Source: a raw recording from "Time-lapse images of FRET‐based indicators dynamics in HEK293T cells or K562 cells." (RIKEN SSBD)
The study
Clustered protocadherins are cell-surface adhesion proteins involved in neuronal self-recognition. The authors test FRET indicators of protocadherin binding between cells. Two separately transfected live human HEK293T populations were mixed and imaged 24 h later: one expresses mouse γB2 with the donor mTurquoise2 in EC1, the other γB2 with the acceptor Venus in EC5. Both lack the intracellular domain.

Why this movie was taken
It is one of a set of one-minute acceptor-photobleaching tests comparing original with optimized linkers and matched with mismatched protocadherin pairs. This one is a matched pair with original linkers. Both panels show the same 27.6 x 7.2 µm field at a cell-cell contact (confocal, 60x, one plane). Top, cyan: donor (405 nm excitation). Bottom, yellow: Venus excited directly at 515 nm, not a FRET channel. 60 frames, about 1.03 s apart, 0 to 61.0 s. Between frame 10 (9.3 s) and frame 11 (10.4 s), a 515 nm pulse was aimed at an undrawn 2.8 µm circle, about 30% from the left and 40% from the top of each panel. In this assay, donor brightening in the spot would indicate FRET there. Lightly smoothed, enlarged 3x (0.046 µm per pixel), fixed contrast per channel; no drift or fading correction.

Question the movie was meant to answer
How do donor and acceptor signals at the contact behave before and after the pulse, inside and outside the targeted spot?

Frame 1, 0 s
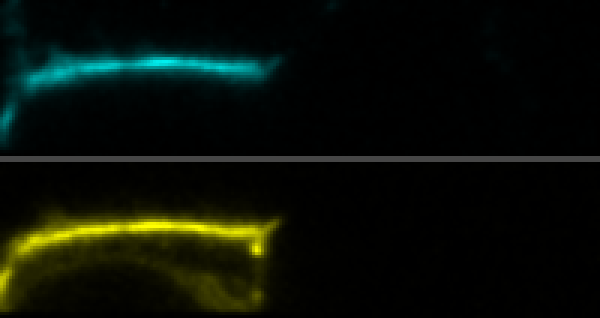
Two HEK293T cells are holding on to each other through γB2 protocadherin, and the molecules have gathered where the membranes meet. Mature γB2 travels through the secretory pathway to the surface. From other structural work, EC1–EC4 of partners on opposing cells bind antiparallel, so EC1 of one lies against EC4 of the other. A donor in EC1 should therefore sit near an acceptor in the partner's EC5, perhaps close enough for FRET. Without the intracellular domain, adhesion here rests on the extracellular and transmembrane parts.

Before the pulse, mTurquoise2 and Venus follow the same thin, gently arched contact, which bends down around the left shoulder of the Venus cell. The Venus cell lies below: its interior holds a dim network around a dark dome, probably ER around the nucleus, and its free side wall is much fainter than the contact apart from a bright spot near the corner. The donor cell presumably lies above, with little donor signal away from the contact. This enrichment fits trans-binding that traps both partners, but a shared line does not prove FRET, since light microscopy cannot resolve the gap. Destroying Venus locally will test whether it is quenching the donor.

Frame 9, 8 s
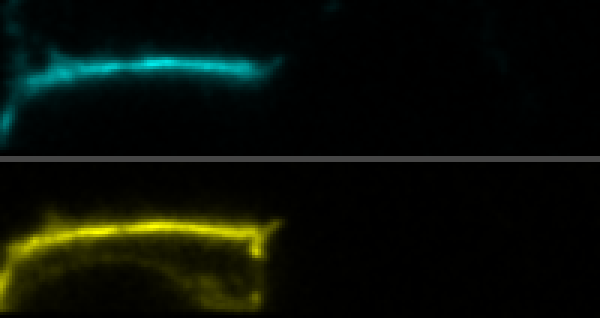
The adhesion holds steady through this untouched baseline: mTurquoise2 and Venus still trace the same arched contact, with the same brighter middle stretch. The γB2 molecules therefore stay gathered between the cells, as expected if trans-binding holds them there, although unbleached signal cannot show whether individual molecules are exchanging.

Both fluorophores dim slightly along the contact, and Venus also dims inside its cell. Such a shared loss is more likely bleaching by the imaging light than γB2 leaving the junction, though a small focus shift could contribute. Any donor rise after the pulse must be judged against this falling baseline.

The membranes stay lively at the edges. A small tuft at the left shoulder wavers in both channels, probably a ruffle or fold, and the bright Venus spot below the free corner becomes less rounded and merges with the side wall. That spot could be a membrane fold or a vesicle; these frames cannot tell.

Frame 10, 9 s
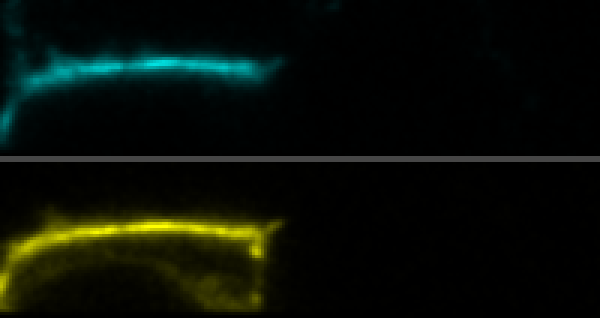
The adhesion does not visibly change in this last second before the pulse. mTurquoise2 and Venus still follow the same arched contact with the same brighter middle, and the small differences along it are no larger than frame-to-frame flicker. γB2 is therefore in a near-steady distribution on both cells, so an abrupt change confined to the target would be hard to blame on the junction already rearranging.

The target falls on that bright middle stretch, where both partners are plentiful. Contact on either side should serve as an internal control, and it is also a reservoir: if Venus-tagged γB2 is mobile, unbleached molecules could drift in and refill the spot, whereas tightly held molecules would leave a lasting gap.

The Venus spot below the free corner stands out a little more from the wall again, but it remains dimmer and longer than at the start. One frame is too little to say that its merging has reversed.

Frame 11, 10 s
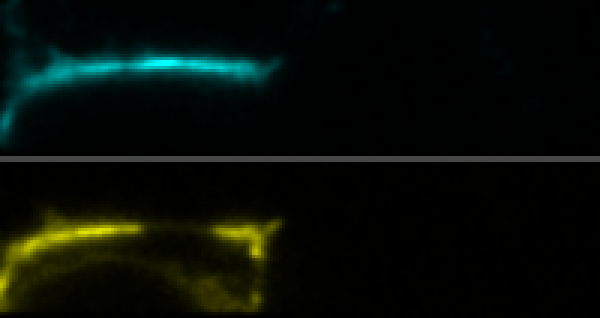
The pulse has destroyed almost 90% of the Venus fluorescence on a stretch of contact about 3 µm long, and the mTurquoise2 facing it has brightened by about 16% within the same second. The donor rises by a similar fraction in both halves of the target, while untargeted contact on either side does not rise with it. That reverses the slow baseline fading, so a focus shift or γB2 gathering there is unlikely. The simplest reading is that Venus had been taking energy from mTurquoise2, and donors whose acceptors were bleached now emit it themselves. Because the tags are on different cells, this supports γB2 partners lying within FRET range, roughly 10 nm, across the junction. Two artefacts could mimic it. Bleached Venus could become a cyan emitter, which an acceptor-only contact would test. The pulse could also activate the donor, as yellow-range light raised CFP and Cerulean by 10–15% in other work (PMC3072413); a donor-only contact would test that.

The adhesion itself has not opened: mTurquoise2 runs unbroken across the gap, so Venus lost its light while the γB2 carrying it probably remains. The bleaching spills past the target: Venus drops by about a fifth on the contact toward the free corner, and the pool inside the Venus cell just beneath the gap is bleached too.

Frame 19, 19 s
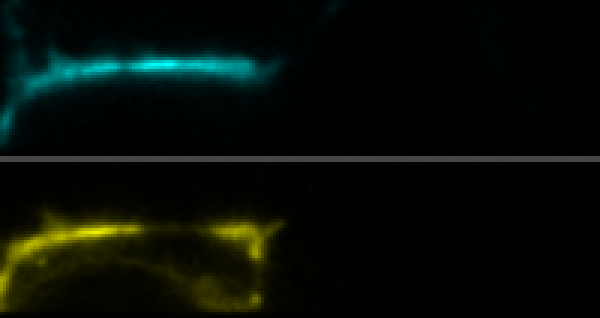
The γB2 junction keeps the scar of the pulse: nine seconds on, the Venus gap is still open and its ends have scarcely moved or blurred. Freely diffusing membrane proteins (around 0.1 µm²/s or faster in other cells) would have spread a micrometre or more by now, softening those ends and beginning to refill the gap. Venus-tagged γB2 is therefore mostly held in place, probably by its trans partners. Other structural work shows protocadherins also pairing side by side on one membrane and building linked zipper-like arrays, which could explain this immobility without the intracellular domain.

mTurquoise2 stays bright opposite the gap, easing down only slightly, as expected if donors still face bleached acceptors and imaging light slowly fades them. A brief, quickly reversed switching-off of Venus is now less likely, but lasting photoconversion is not excluded.

Inside the Venus cell, the dim network shifts and a small spot becomes visible near the left shoulder, possibly a γB2-carrying vesicle, so the cell remains active while its junction stays put.

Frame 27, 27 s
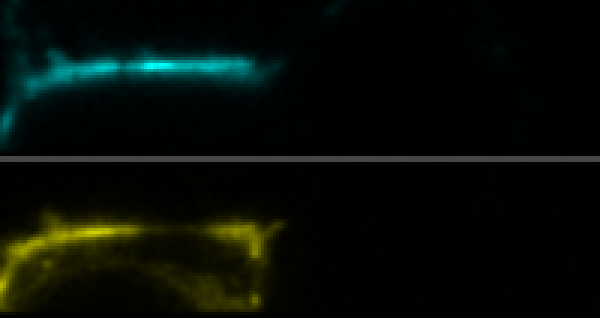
The γB2 junction exchanges little: 17 seconds after the pulse, the Venus gap keeps its length and its edges have softened only slightly. Freely mobile protein would by now have substantially refilled a gap this short, so the longer wait strengthens the case that most Venus-tagged γB2 is held in place. A faint Venus line still crosses the gap without clearly growing, so it is probably mostly unbleached residue, though a small mobile fraction could hide in it.

The donors no longer behave alike along the gap. Compared with unbleached contact, mTurquoise2 keeps its full rise in the half toward the shoulder, but in the half toward the free corner the excess has fallen to about half. Returning acceptors, faster fading of unquenched donors or local rearrangement could each do this. A pre-existing dip just outside the gap on the shoulder side also deepens in both tags, which points to membrane or γB2 shared by the two cells rather than to Venus alone.

The small Venus spot near the left shoulder wanders by less than a micrometre. It touches the contact for about three seconds, then comes away still distinct, so it shows no sign of fusion. That suits a tethered or crowded vesicle so far.

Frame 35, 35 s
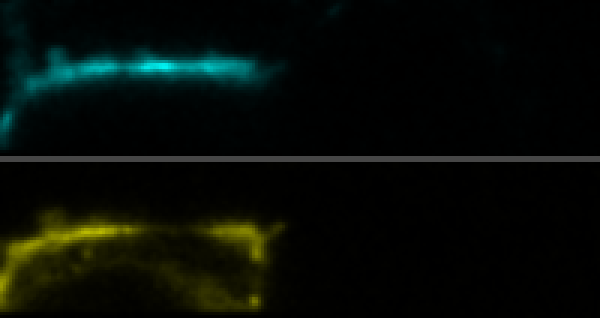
The γB2 junction still does not repair its Venus gap: 25 seconds after the pulse the dark stretch is about 3 µm long, and the faint line across its core has not clearly grown. Its edges are a little softer, and the one nearer the free corner has begun to creep inward by about 0.2 µm at its foot. Exchange is therefore slow, but perhaps not absent. mTurquoise2 keeps its excess over unbleached contact in the shoulder-side half of the gap and little of it in the other half, so lasting unquenching is clear only on one side. Bleached Venus inside the cell just beneath the gap has recovered slightly, as expected if ER or vesicles are more mobile than the junction, though the network is also moving there.

The clearest activity is a spot beneath the contact. From the shoulder it advances along the underside of the contact by about 2 µm in seven seconds, roughly 0.3 µm/s, dimming midway but leaving a faint blob at successive positions before brightening again with a fainter neighbour beside it. This is most likely one γB2-carrying vesicle or endosome drawn along by a motor, partly out of the focal plane on the way. A second vesicle taking over during the dim frames cannot be excluded. It is not seen fusing with the contact.

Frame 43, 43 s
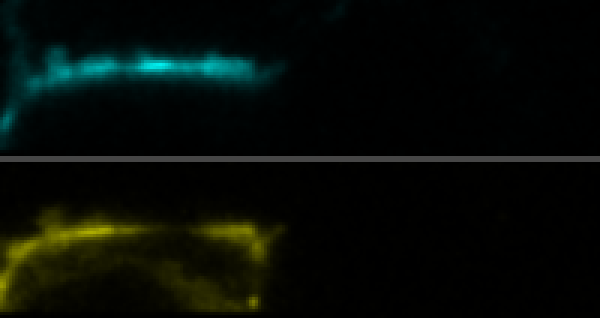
The γB2 junction still holds its scar 33 seconds after the pulse, but the scar is slowly narrowing at its foot. The end of the Venus gap nearer the free corner has crept inward steadily, by about 0.3 µm since the pulse, while the core of the gap stays dark. Slow entry of unbleached γB2 could do this. The contact's free end has also drawn in by a similar amount, so sliding or shortening of the membrane is another possibility.

mTurquoise2 is still brightest in the shoulder-side part of the gap. That stretch was already brighter before the pulse, so its brightness partly reflects donor density; against its own baseline and the unbleached contact it remains raised, whereas the half toward the free corner is close to the level of its surroundings. The Venus gap tests the mobility of the acceptor side only: a donor arriving opposite bleached Venus would be unquenched too, so donors could exchange unseen.

Inside the Venus cell, both small spots beneath the contact fade over about four seconds, with no matching brightening of the membrane. They probably left the focal plane. The perinuclear network keeps shifting, so the cell stays active beneath a stable junction.

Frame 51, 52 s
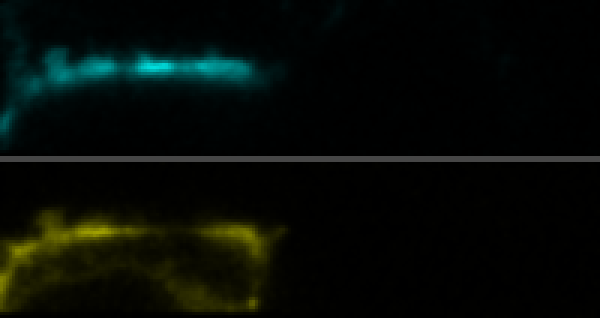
The γB2 junction exchanges its bleached acceptors only slowly: 42 seconds after the pulse the Venus gap remains open with a dark core, while the foot of the end nearer the free corner continues its gradual creep inward and both edges are clearly softer than just after the pulse. A mostly held Venus-tagged pool, probably kept by trans partners and perhaps by side-by-side arrays, remains the best reading, with a slow fraction entering from the sides or the membrane itself shifting.

The donor side is becoming patchier. mTurquoise2 keeps its brightest segment facing the shoulder-side part of the gap, but the dip beside it toward the shoulder deepens, and a second, shallower dip is now plain within the gap. The first dip deepens in Venus as well. γB2 on both cells may be gathering into patches, or the membranes may be buckling: the contact line looks thicker and flatter, and the tuft at the shoulder has become a rounded knob.

Inside the Venus cell, the perinuclear network continues to shift around the dark dome, probably ER remodelling. No distinct new vesicle is seen reaching the gap, so secretory delivery is not visibly repairing it.

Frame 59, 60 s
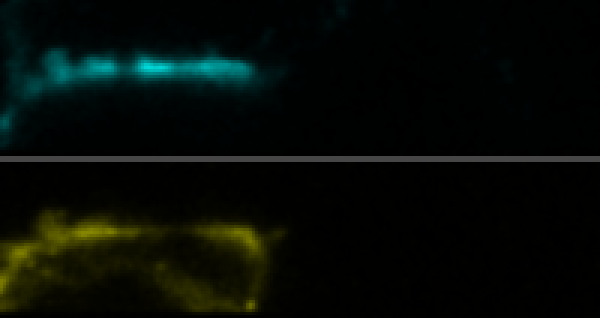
The γB2 junction ends the minute with its acceptor scar still open: 50 seconds after the pulse, the Venus gap is nearly as long at half depth, but its edges are about twice as soft as at first and its foot toward the free corner lies about 0.5 µm farther in. The contact is a membrane sheet seen edge-on and the pulse probably bleached it above and below this plane too, so refilling would have to come largely from the sides. If all of this softening were diffusion, it would be only about 0.01 µm²/s, some tenfold slower than LI-cadherin in HEK293 contacts (0.12 µm²/s; PMC3478510). Venus-tagged γB2 is therefore strongly slowed or mostly held, though trans-binding as the cause remains an inference, and tilting of the membrane could add to the blur.

mTurquoise2 keeps its bright segment and neighbouring dips, with little further change in this interval. The case for FRET rests on the abrupt donor rise at the pulse, confined to the bleached stretch; a mismatched pair, an acceptor-only contact and a donor-only contact would test specificity, photoconversion and donor activation.

Inside the Venus cell, the network over the dark dome becomes patchier, probably ER shifting through the focal plane, without visible delivery to the gap.

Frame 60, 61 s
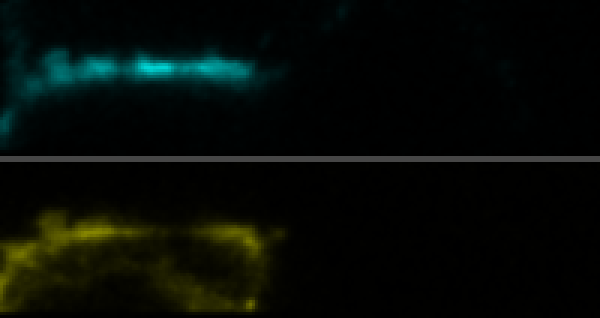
The γB2 junction does not visibly change in this final second: the Venus gap stays open 51 seconds after the pulse, and small differences along its flanks and in the side wall are no larger than flicker. Most Venus-tagged γB2 has therefore not exchanged with its unbleached neighbours within the minute. The flanks do fade gradually into the gap, on both sides, so slow mixing at the edges remains possible.

mTurquoise2 keeps the same patches, and its brightest one faces only the shoulder-side part of the gap, whereas Venus is weakest around the gap's middle. Final donor brightness therefore probably reflects local γB2 density as well as unquenching, and is not a map of FRET. The evidence for binding within FRET range remains the sudden donor rise at the pulse, measured against each stretch's own baseline and the unbleached contact beside it.

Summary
HEK293T cells carrying γB2 tagged with mTurquoise2 or Venus meet at a contact where both tags are concentrated, consistent with γB2 on one cell holding γB2 on the other. From 0 to 9 s both tags keep this distribution while fading slightly, probably from imaging light. At 10 s the pulse removes almost 90% of Venus fluorescence from about 3 µm of contact, and mTurquoise2 facing it brightens by about 16% within the same second. Bleached Venus can no longer accept energy, so this fits release of donor quenching. The adhesion itself does not open. Venus does not substantially refill the gap by 61 s, so most acceptor-tagged γB2 is held in place, probably by trans partners and perhaps by lateral arrays. Its edges do soften about twofold, and the foot nearer the free corner creeps inward by about 0.5 µm, which fits slow exchange, membrane movement or both. A vesicle-like spot travels about 2 µm beneath the contact between 27 and 34 s, but no spot visibly reaches the gap.

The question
Partly answered. Before the pulse (0–9 s), both signals fade slightly all along the contact. In the first frame after it (10 s), Venus drops sharply in the target and mTurquoise2 rises by a similar fraction in both halves of it, while untargeted contact shows no comparable rise. Afterwards the Venus gap persists and both tags fade outside it. The donor's excess over unbleached contact lasts in the half toward the shoulder but mostly disappears in the half toward the free corner by about 31 s. This supports FRET between γB2 molecules on opposing cells. The jump corresponds to an apparent efficiency of about 14%, averaged over bound and unbound donors and slightly underestimated because some Venus survives. Two replicate contacts with the same linkers behave similarly, with rises of about 17–22% and gaps that stay open. Because other cyan proteins gain 10–15% from yellow-range light alone (PMC3072413), donor-only, acceptor-only and mismatched contacts are needed to settle specificity, and the companion linker movies to settle the effect of linkers.

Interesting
1. Venus-tagged γB2 refills the gap very slowly (about 0.01 µm²/s if all edge softening is diffusion), although it lacks the intracellular domain. E-cadherin without its cytoplasmic tail recovers quickly (PMC4728362), whereas tailless γB4 builds ordered zigzag arrays between cells (PMC11830823), so extracellular binding may be enough to hold γB2. I am fairly sure of slow exchange, but not of its cause. Compare recovery at the contact with free membrane, and with trans- or cis-binding mutants, over several minutes.

2. The donor contact grows patchier from about 19 s on. A dip just outside the gap, already present at 0 s, deepens in both channels, and a second forms inside the gap. γB2 may be clustering, or the membrane may be buckling out of focus, since the line also thickens from about 0.6 to 0.8 µm. The patches are clear; their cause is not. Take z-stacks with a separate membrane dye, with and without the pulse.

3. The tuft at the shoulder swells from a thin finger into a knob in both channels from about 35 s, while the contact flattens by about 0.2 µm and its free end draws in by about 0.4 µm. Both cells' membranes may be folding out together while still bound. I am moderately sure of the shape change, much less of shared folding. Three-dimensional or electron microscopy could test this, and actin inhibition could test what drives it.

